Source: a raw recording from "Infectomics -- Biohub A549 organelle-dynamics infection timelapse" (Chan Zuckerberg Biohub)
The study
Live A549 human lung adenocarcinoma cells carrying fluorescent reporters are filmed on Mantis, a label-free and light-sheet microscope, with or without virus, to build a collection on organelle dynamics during infection. With this marker there are 16 Zika fields (well B3) and 4 uninfected fields (well A3).

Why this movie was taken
It is one of the Zika fields (MOI 5), not chosen for what it shows; it may be uneventful. Left: fluorescence, green = TOMM20 (mitochondria; inferred from plate name and signal pattern, as the archive labels all wells G3BP1), magenta = pAL17, a viral infection reporter. From general knowledge, not the record, such sensors are anchored in the endoplasmic reticulum and move into the nucleus when the viral protease cuts them. Right: label-free phase, one plane. 67 frames, 30 min apart, 3 to 36 h after infection (archive's clock); 0.227 µm per pixel. Magenta is missing in frame 10. Fluorescence is a projection that may not span the whole cell depth, with gamma 0.7 and fixed contrast; bright parts can saturate. Bleaching, drift and focus are uncorrected. Fields of one well may overlap.

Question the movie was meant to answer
Do the reporter's brightness and location, the mitochondria and cell shape change over time after Zika virus is added, and if so when and in which cells?

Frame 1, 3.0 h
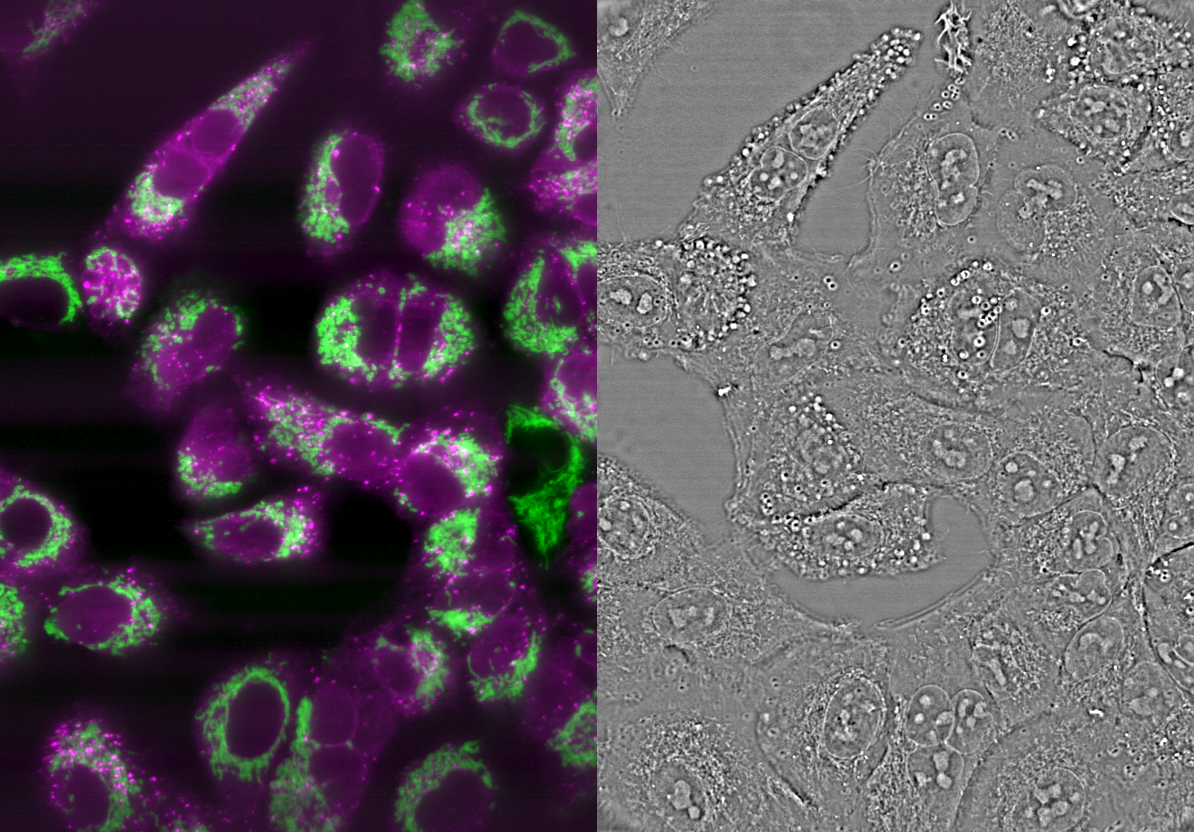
These are A549 cells, a lung epithelial tumour line growing as a flat, incomplete sheet, three hours after Zika virus was added. Zika is known to enter by endocytosis and translate its RNA genome at the endoplasmic reticulum (ER), where the NS2B-NS3 protease cuts the viral polyprotein. If pAL17 works as similar sensors do, that protease will also free the reporter from the ER to enter the nucleus. The experiment asks whether and when this happens, and whether mitochondria and cell shape change with it.

For now most cells look intact: they are spread, with smooth nuclear outlines and distinct nucleoli in phase. TOMM20 marks short rods and threads gathered beside or around nuclei, with no general collapse or swelling. pAL17 is mostly faint, with a nuclear haze, rims and cytoplasmic puncta that may be reporter in vesicles or aggregates. Because a projection adds signal above and below the nucleus, and three hours is early for much protease, I take this haze as probable baseline, not infection.

Cells already differ. One with dense mitochondria has almost no reporter, so it could be infected unseen. A small, compact cell is crowded with reporter patches, and several cells carry refractile droplets or blebs, suggesting pre-existing stress in some.

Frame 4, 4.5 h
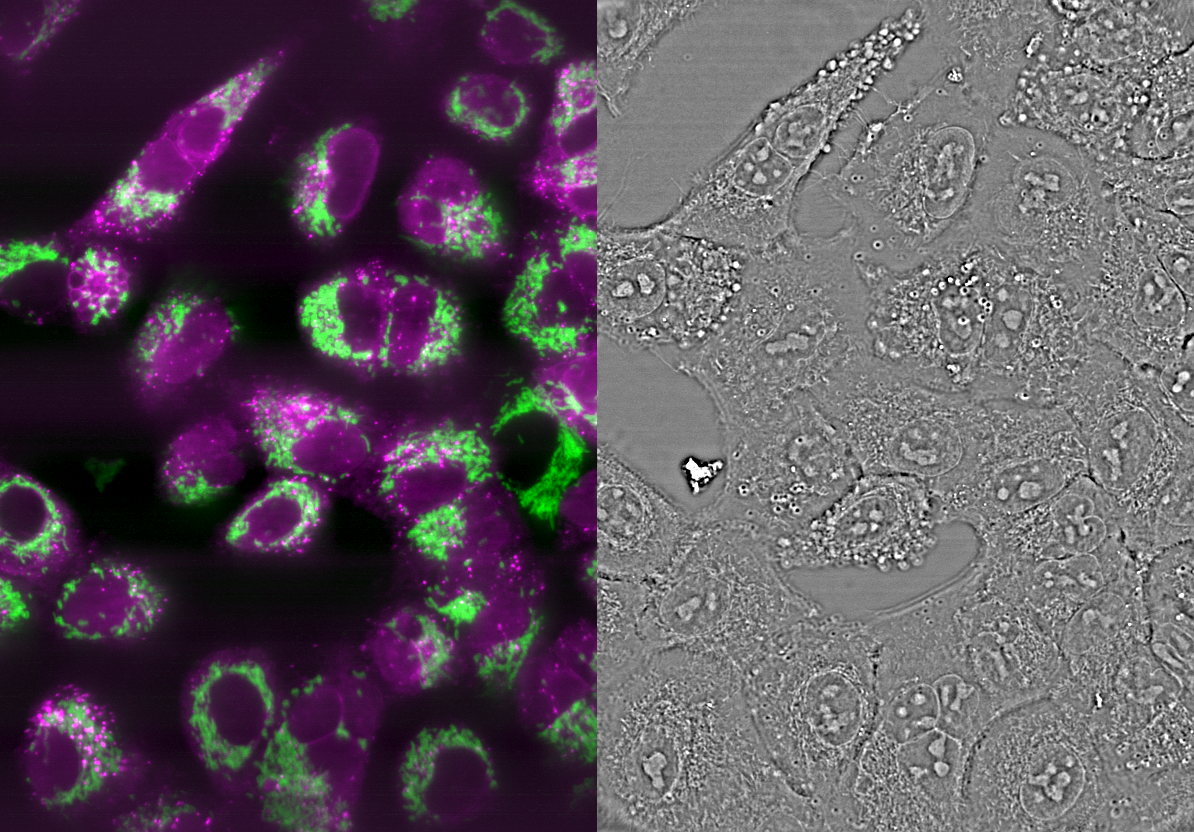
The cells are still moving and adjusting their adhesions, with no clear sign that viral protease has freed the reporter. Nuclear pAL17 stays about as faint as at three hours, which supports the baseline reading. In the mitochondria-rich cell lacking reporter, the nucleus stays dark, so the haze elsewhere probably reflects reporter expression rather than general background.

The main change in pAL17 is in the cytoplasm: puncta become brighter or more crowded among the mitochondria of several cells, most clearly in a central cell by 3.5 h and onward. They may be reporter collecting in lysosomes or aggregates, or ER reorganising; a focus shift could add to the effect, and none of these shows cleavage.

Beside the central gap, one droplet-bearing cell draws in its tapered end, and its mitochondria go from a lopsided cluster to a ring around the nucleus. Near the elongated pair of nuclei, which share one spindle-shaped outline but have separate mitochondrial clusters at its two ends and so may be two abutting cells, neighbouring lamellae spread into the open space and narrow it. TOMM20 rods and threads persist, so mitochondria are being repositioned with cell shape, without general fragmentation.

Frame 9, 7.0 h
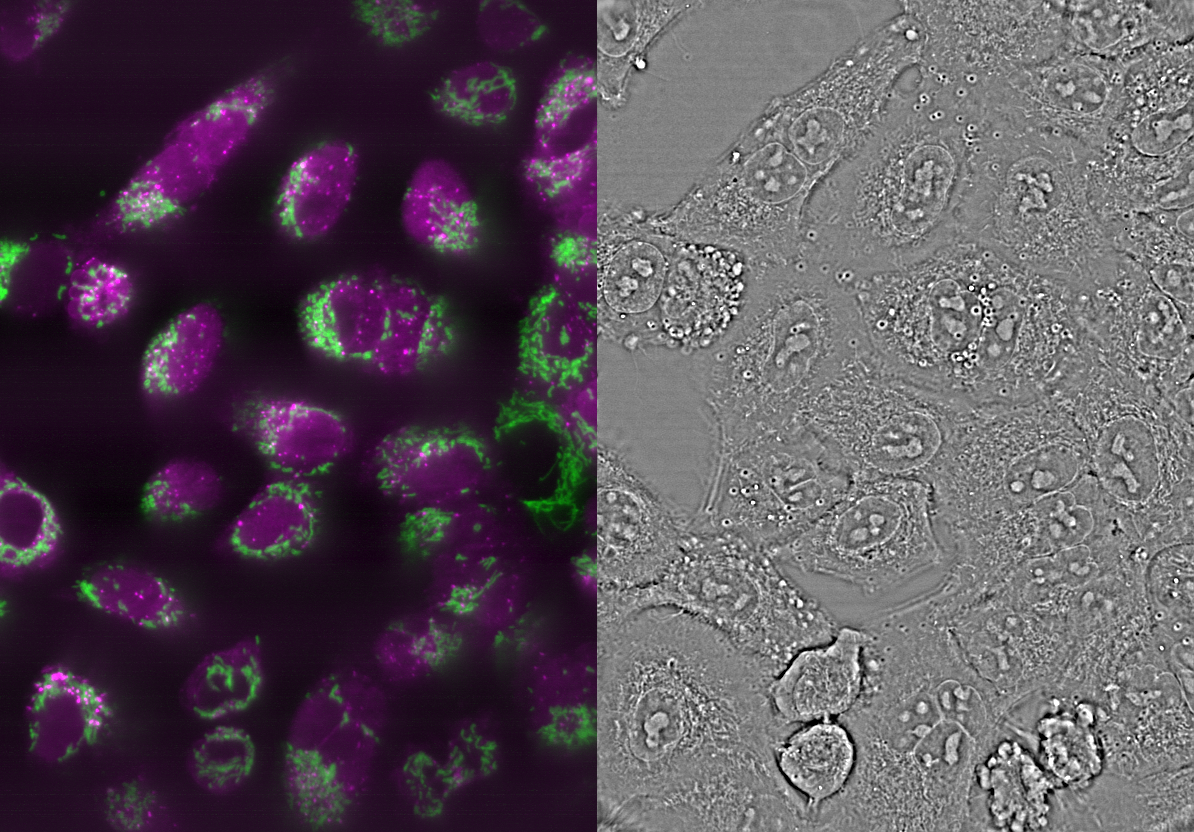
Two cells in the lower part of the sheet enter mitosis, so those cells are still cycling after virus was added. The first rounds up by 6 h, losing its nuclear outline and nucleoli, and becomes a sphere held by retraction fibres at 6.5 h. By 7 h it is two daughters, each with its own TOMM20 network and one already spreading. The second cell is round at 6.5 h and two heavily blebbing lobes at 7 h, with mitochondria in both. Vigorous blebbing can accompany cytokinesis, so this is probably division, but apoptosis cannot be excluded until the lobes respread or fragment.

The cell beside the central gap blebs again, then flattens, and the elongated pair loses its marginal droplets while the neighbouring gap closes. This weakens my earlier stress reading for these cells; their blebs look like reversible cortical activity.

At 7 h, mitochondria dim across cells while puncta appear over nuclei. Such an abrupt, shared change suggests a focus shift, not reporter cleavage.

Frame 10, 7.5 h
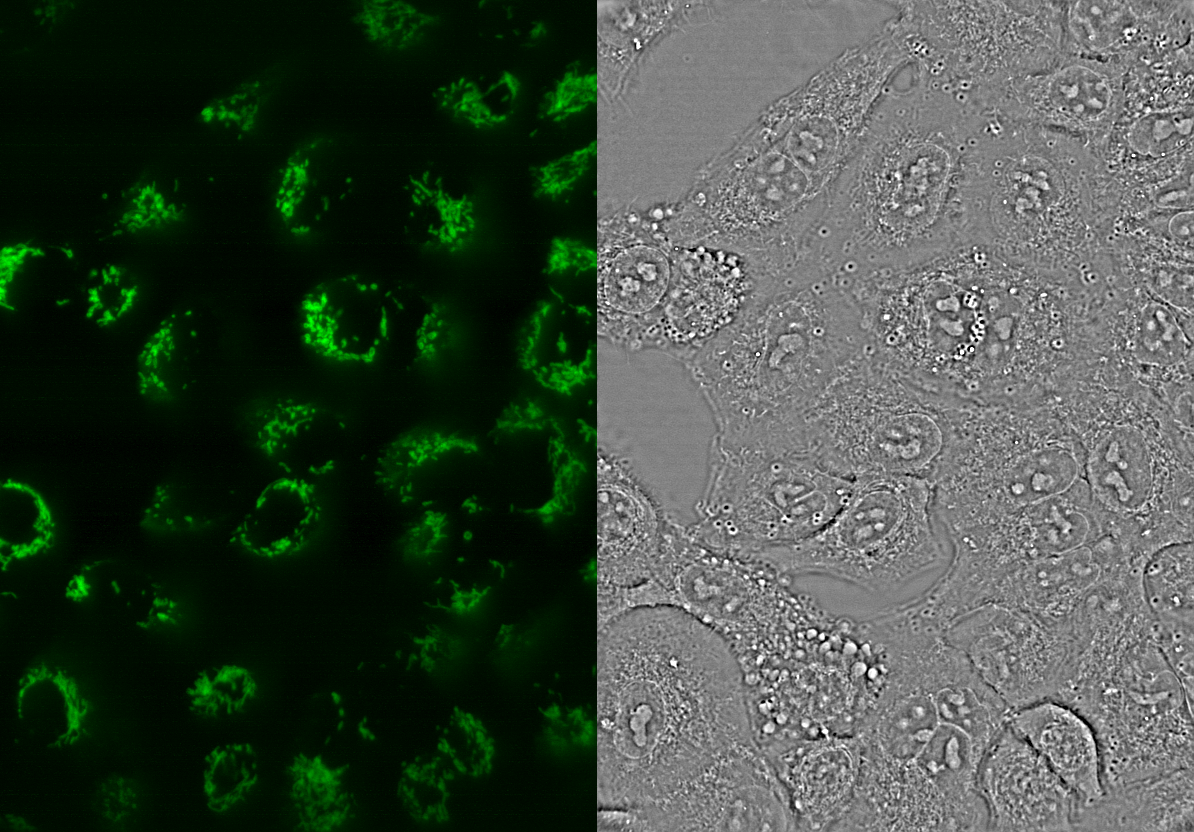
Both dividing pairs are rebuilding their interphase shape. The two violently blebbing lobes have stopped blebbing and spread into smooth-edged, adjoining cells, each with its own TOMM20 cluster. Such quick recovery fits late cytokinesis and makes my apoptosis alternative unlikely. In the earlier pair, the lower daughter has flattened, and its nucleus and nucleoli are visible again. Its sister has also lost its compact shape but is now covered in round blebs, though its mitochondria remain a coherent cluster. Probably its cortex is still contracting unevenly while it re-adheres; respreading would confirm this, fragmentation would not. The daughters of one division can therefore settle at different speeds.

Elsewhere, mitochondria remain discrete rods and short threads beside nuclei, with no general swelling or collapse. The small, compact cell is still densely granular and blebbed, unlike those that recovered.

pAL17 was not recorded at this time point, so its absence says nothing about reporter loss or protease activity.

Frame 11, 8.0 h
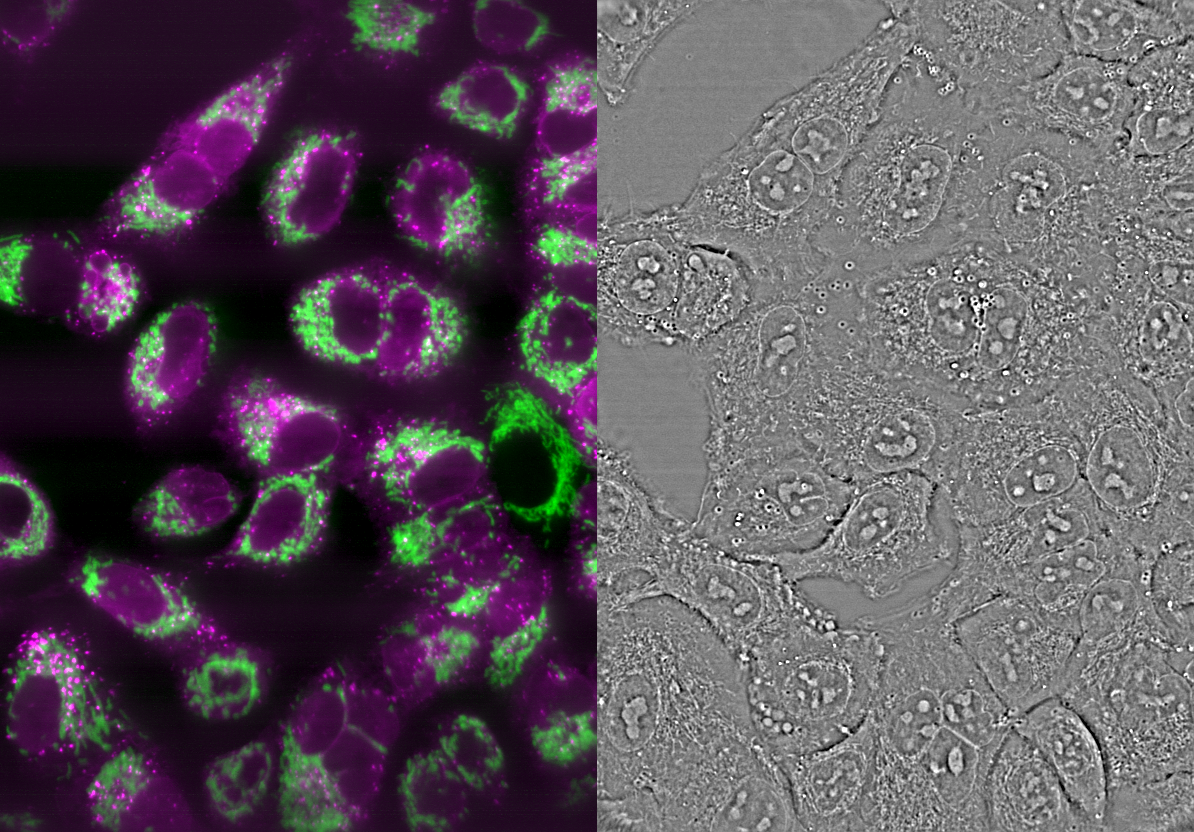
The blebbing daughter has finished re-adhering: it has flattened beside its sister, only a few marginal blebs remain, and its nucleus, nucleoli and perinuclear ring of mitochondria are distinct again. This confirms delayed respreading rather than death, so both divisions yielded intact daughters. The small, compact cell has also lost most of its blebs and smoothed its surface. It is still crowded with pAL17 patches, but its blebbing now looks at least partly reversible, which weakens my view of it as failing.

With pAL17 recorded again, there is no clear sign of protease release. Most nuclei carry a modest haze without standing out from the reporter-rich cytoplasm. Fine lines outline nuclei and cross some of them, probably envelope folds, as expected for reporter still tethered in ER membrane. The mitochondria-rich cell still lacks reporter.

Mitochondria look brighter and denser in nearly all cells at once. This probably reflects restored focus, supporting the focus explanation at 7 h, not sudden growth.

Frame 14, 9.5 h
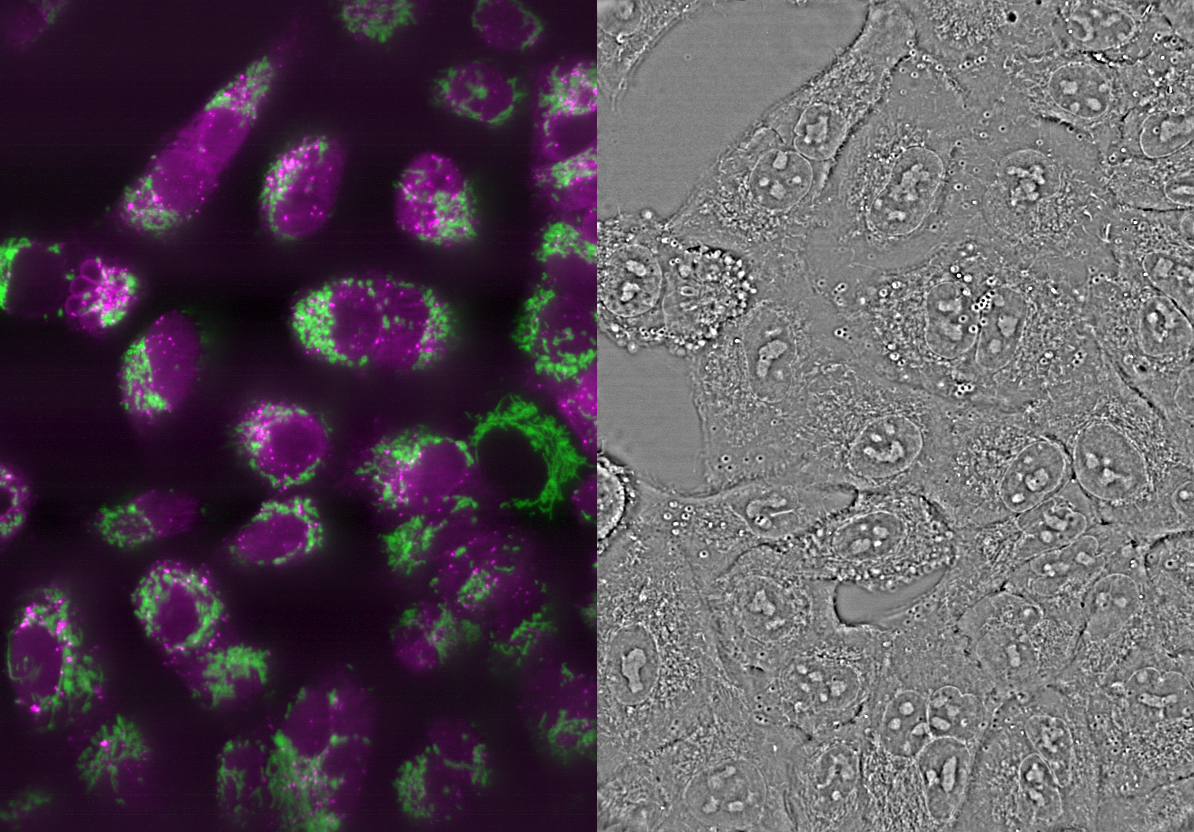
The sheet is still remodelling through cycles of contraction and respreading, with no convincing sign of viral protease cleavage. Below the central gap, an elongated cell gathers mitochondria into a tapered tail by 9 h, then loses the tail by 9.5 h, leaving a TOMM20 ring around its nucleus. Probably its trailing end detached and actomyosin tension pulled it in, carrying the mitochondria along.

The cell beside the gap starts blebbing again by 9 h and remains blebbed as the gap shrinks. The small, compact cell, largely smooth at 8 h, is densely blebbed by 9 h. Its pAL17 forms loops around several rounded, reporter-poor compartments, as the nuclear envelope of a lobed nucleus would, although vacuoles are possible. Its recovery of shape was therefore temporary; recurrent cortical contraction or stress could explain this. At the sheet's edge, another cell has rounded up by 9 h, perhaps for mitosis, but it is cut off by the field.

Nuclear pAL17 puncta and haze increase at 8.5 h, recede at 9 h and return at 9.5 h as mitochondria dim in many cells. That alternation fits focus shifts, not progressive reporter release.

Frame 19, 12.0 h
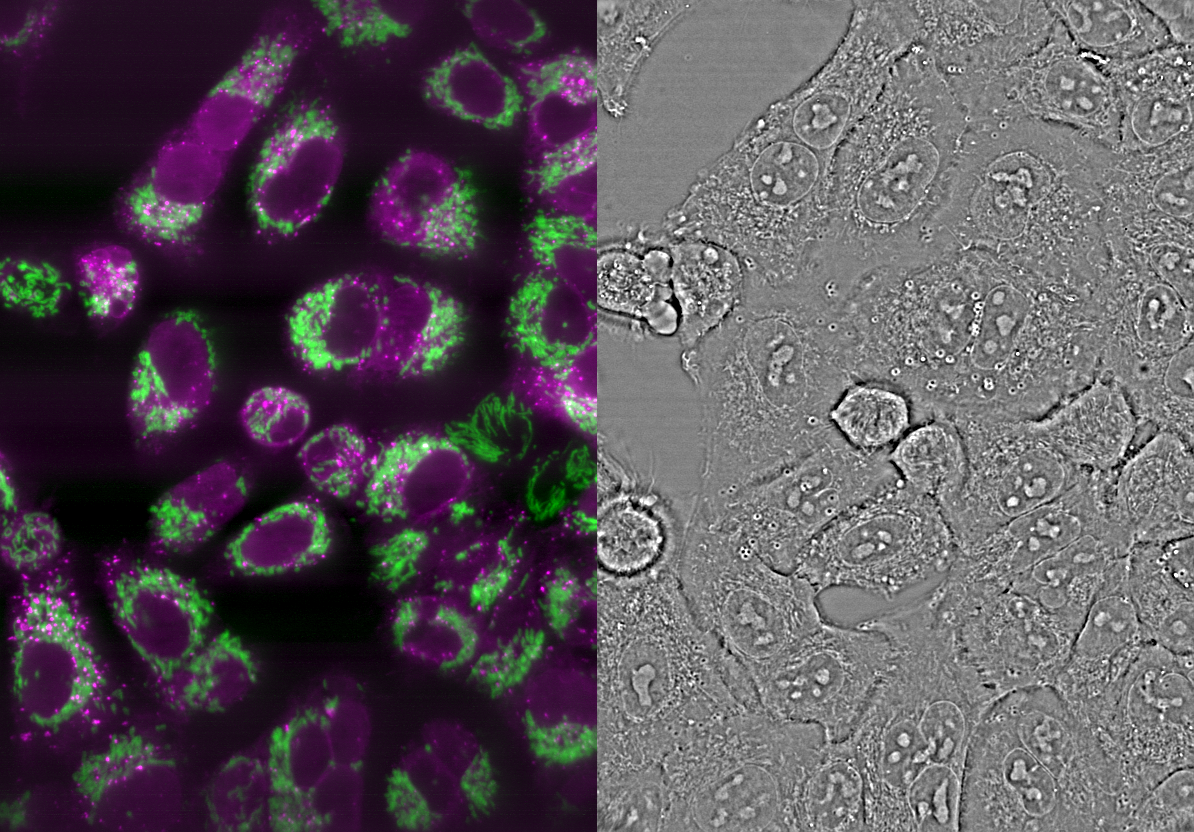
Cell division continues in the infected well, still without clear evidence of reporter cleavage. The reporter-bearing cell above the central gap contracts by 11 h, becomes a sphere at 11.5 h and is two daughters at 12 h. At the sphere stage, TOMM20 and pAL17 form a ring around a dark centre, as expected if the spindle and chromosomes exclude mitochondria and ER. Each daughter inherits mitochondria and reporter puncta.

The mitochondria-rich cell lacking reporter follows almost the same course, ending as two thread-filled clusters, both still reporter-poor. At the sheet's edge, a third cell, also poor in reporter, rounds by 11.5 h and then forms large blebs, probably cytokinesis. The neighbouring compact cell retracts and smooths while its pAL17 still outlines rounded lobes, so the lobing does not depend on surface blebbing. Lower at this edge, the cell rounded since 9 h has not divided, perhaps a delayed mitosis or stress.

Smooth nuclear pAL17, clearest in the elongated pair, was largely present before and has not risen. Clearer nuclei and brighter mitochondria across the sheet suggest better focus, so I do not read it as cleavage.

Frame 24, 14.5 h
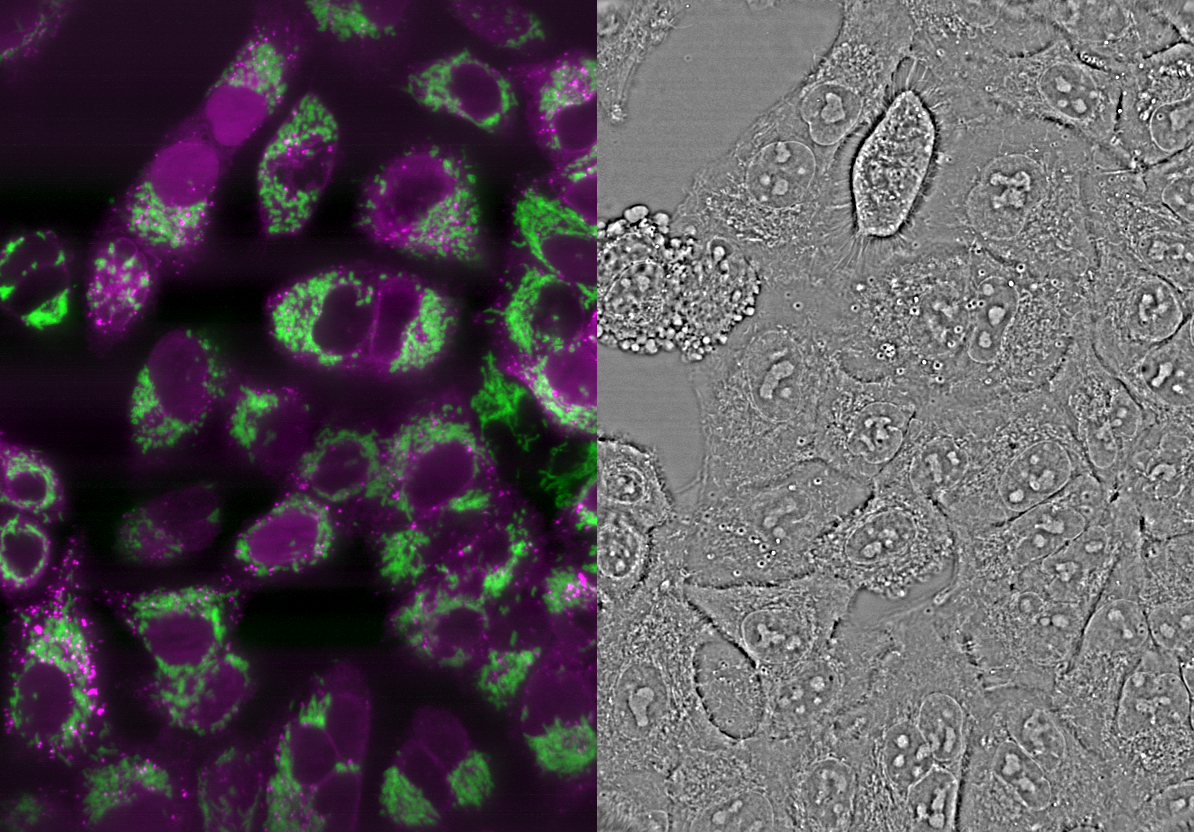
The sheet keeps dividing, but a few cells may now be accumulating nuclear reporter. Both nuclei of the elongated pair become smoother and brighter in pAL17 by 14 h and stay so at 14.5 h, and the blebbed cell beside the central gap shows a similar rise, by about a third, from 13 h. Other nuclei, such as the two in the droplet-rich central patch, get no brighter, so focus alone explains this less well. These are candidates for protease release, but all had baseline haze and need a sustained rise.

The cell rounded since 9 h divides by 13.5 h, showing that it was in slow mitosis of about four hours; its daughters rebuild TOMM20 rings around nuclei. The pair above the gap respreads. Beside the elongated pair, another cell abruptly retracts at 14.5 h, its nuclear outline fading and mitochondria spreading inward, probably mitotic entry.

At the sheet's edge, the compact cell and its reporter-poor neighbour stay densely blebbed for two hours. Yet from 12.5 h the neighbour's mitochondria outline two dark nuclei side by side, so it probably completed nuclear division; whether it fully separated is hidden by the field edge. Its trouble is in respreading, from stress or slow re-adhesion.

